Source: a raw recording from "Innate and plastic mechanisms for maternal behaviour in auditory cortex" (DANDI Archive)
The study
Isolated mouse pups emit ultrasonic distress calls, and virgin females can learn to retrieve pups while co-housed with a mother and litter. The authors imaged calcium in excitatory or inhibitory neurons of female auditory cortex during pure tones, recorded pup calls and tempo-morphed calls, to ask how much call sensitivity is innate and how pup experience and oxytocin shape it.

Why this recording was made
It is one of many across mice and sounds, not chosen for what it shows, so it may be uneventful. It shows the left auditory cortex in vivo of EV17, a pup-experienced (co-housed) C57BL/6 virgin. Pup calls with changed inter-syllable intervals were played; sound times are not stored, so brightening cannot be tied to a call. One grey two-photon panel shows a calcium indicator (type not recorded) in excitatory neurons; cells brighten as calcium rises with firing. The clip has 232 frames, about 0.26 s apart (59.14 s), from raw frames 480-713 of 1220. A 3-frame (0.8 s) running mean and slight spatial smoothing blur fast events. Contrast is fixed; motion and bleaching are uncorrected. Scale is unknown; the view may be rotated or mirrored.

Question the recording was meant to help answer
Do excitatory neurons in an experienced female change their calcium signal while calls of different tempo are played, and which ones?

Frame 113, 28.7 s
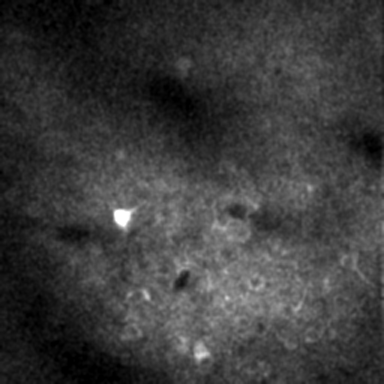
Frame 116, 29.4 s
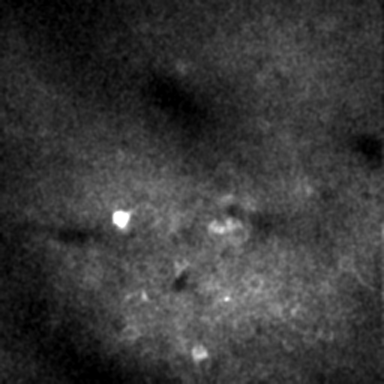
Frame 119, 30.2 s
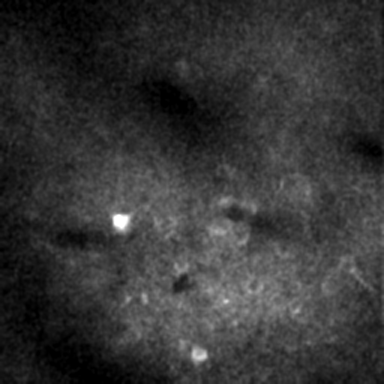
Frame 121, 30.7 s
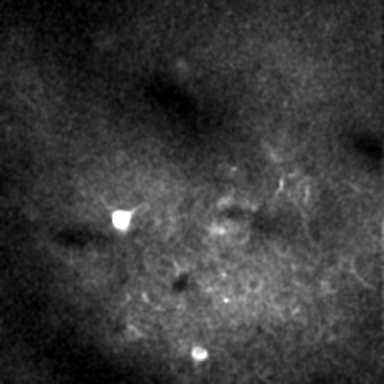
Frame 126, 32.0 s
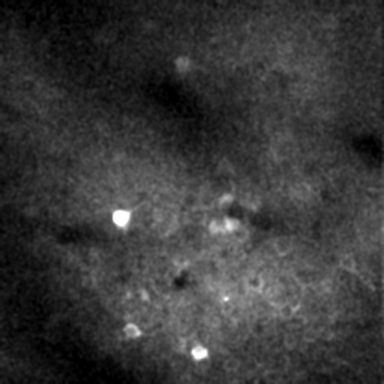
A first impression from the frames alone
Two near-equal field-wide rises recruit different neurons. Seen: neuropil peaks at about 14% (28.9 s) and 13% (39.7 s). The compact neuron and the patch rise strongly only in the first. The ring-shaped neuron rises by about half with a lit process in the second and only slightly in the first. The lower-edge soma joins both. The ring's dark nucleus stays in place, so refocusing fits poorly. Inference: inputs of similar size may carry different content, such as different call morphs, or meet a different network state. If ensembles repeat with a given morph, this would bear directly on tempo tuning. Two events cannot separate this from chance participation.

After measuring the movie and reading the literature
Similar brain-tissue flashes light up different neurons
In a mouse's hearing cortex, two brief brightenings of the whole tissue were joined by mostly different neurons, but with about ten such moments and no sound times this cannot be told apart from ordinary event-to-event variability.

The test that matters most, matching each event to the call played, cannot be run: sound times are not stored. Nor can events be matched to arousal. What can be asked is whether the difference is real and larger than chance.

When the tissue between neurons brightens across a whole two-photon field, many axons and dendrites are active together. Two such moments occur 11 s apart. The tissue rises 16.7% and 14.5%, though with cells masked and local baselines it is 12.8% and 7.0%, so 'near-equal' is generous. Above local tissue, the ring-shaped neuron rises 0.04 then 0.41 and the patch 0.87 then 0.03. The ring's process lights too. Frames at the same position, and the worst-matched frames, show no ring rise, so movement is unlikely. The compact cell, however, was active just before the second event, and its size is clipped by the display; the lower-edge cell joins mainly a later peak.

The two events share 1 of 7 sites. Chance predicts 0.85. Over all 11 events in this clip, overlap is also at chance (p = 0.63). That negative is weak: planted groups were found in 67% of trials if fully separate, and 8% if 90% separate.

My first version of this test had a faulty null, and its claim of chance overlap in all six movies is withdrawn. Corrected, overlap exceeds chance in two of the five other movies, both from this mouse: another call recording, at every setting tried, and the tone recording, at most settings. The other three mice show none. Pooled evidence shrinks when neighbouring events are dropped. Co-activity is also weakly conserved between this mouse's two call recordings (r = 0.27). Some cells of this mouse therefore probably share drive. Since tones show it too, it is not evidence of tempo coding.

The ring neuron fired once here and not in the same-field call recording, so it reveals no preference. The tone recording's tissue signal repeats every 20 frames, while none of five call recordings does; call spacing is unknown, so this settles nothing.

I favour ordinary variability, at about 70%. Different auditory cortex cells answering on each repeat of one sound is published (PMC12685297), as is trial-unique deviation from the population (PMC10956720). What remains new is one further example. The source paper was closed to the tools. The full 1220-frame recording with sound times would decide.

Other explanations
1. Different calls or tempos drive the two events (about 12%). For: groups recur in two EV17 movies. Against: no recurrence in this movie; in the tone movie neuropil locks to a 20-frame (5.12 s) cycle (32% of variance, p<0.001), but in none of the five call movies (p 0.49-0.98). Other periods gave isolated low p-values (this clip 58 frames p = 0.03; movie 643 52 frames p = 0.005), unremarkable after 50 periods each. Call spacing is unknown, so absence of a 20-frame cycle is not proof of no response. Recurring groups would not by themselves show tempo selectivity.
2. Different arousal or network state (about 13%). No trace of state; not excluded; overlaps with the best explanation.
3. Movement (about 3%). Lateral: matched-position frames show no ring rise. Axial: whole-field static structure at frames 155-157 is ordinary (16th-81st percentile). Against me: the tissue around the ring matches its average less well then (7th-11th percentile), though nearby lit processes would also do that; at the 15 worst-matched frames the ring stays within 0.04 of zero.
4. Neuropil bleed (<2%): annulus subtraction leaves 0.41 and 0.87.
5. Different spatial footprint of input: masked-tile correlation between events 0.40, no lower than split-half reliability (0.15, 0.31), so none shown.
6. Processing: the clip is one plane, no projection. The 3-frame mean blurs timing and size but cannot make one cell brighten and spare its surround. Contrast clips the compact cell. The excerpt (234 of 1220 raw frames) leaves only 11 events, the main limit.

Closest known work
Nearest: PMC12685297 (opened): repeated presentation of the same sound in mouse auditory cortex activates different ensembles. Same: area, two-photon, different cells per event. Differs: timed tones, no pup calls. Left as new: only one more example, in a pup-experienced female without sound times.
- PMC10956720 (opened): single-cell deviations from the population response in mouse visual and auditory cortex, spatially correlated and unique to each trial. Differs: timed tones, about 900 cells.
- PMC5519560 (opened): neuropil responses more reliable than nearby somata; visual cortex, gratings.
- PMC4168681 (opened): network events in auditory cortex slices with variable layer 2/3 involvement.
- PMC8387235 (opened): co-housed virgins, auditory cortex by tetrode and photometry; no cell participation.
- PMC4697675 (abstract only): model of discrete population states in mouse auditory cortex, the form a selective reading would take.

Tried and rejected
- First overlap null rejected as under-mixed; replaced by a curveball null with a planted-group power check and spacing and threshold checks.
- Folding neuropil at 12-61 frames: the tone movie locks at 20, 40 and 60; call movies show no convincing period.
- Unmasked maps suggested different footprints (r 0.35 vs 0.80), but the early maps share a baseline and bright cells; gone with cells masked.
- Compact plus patch as a recurring pair: r 0.32 falls to 0.03 without the first event; 0.22 (p = 0.12) in movie 506; 0.40 in the tone movie.
- Split halves of co-activity: this movie r 0.33 (p = 0.0015), movie 506 r 0.11 (p = 0.12).
- Failed runs: a check and the second part of a check (redone in 8 and 33).

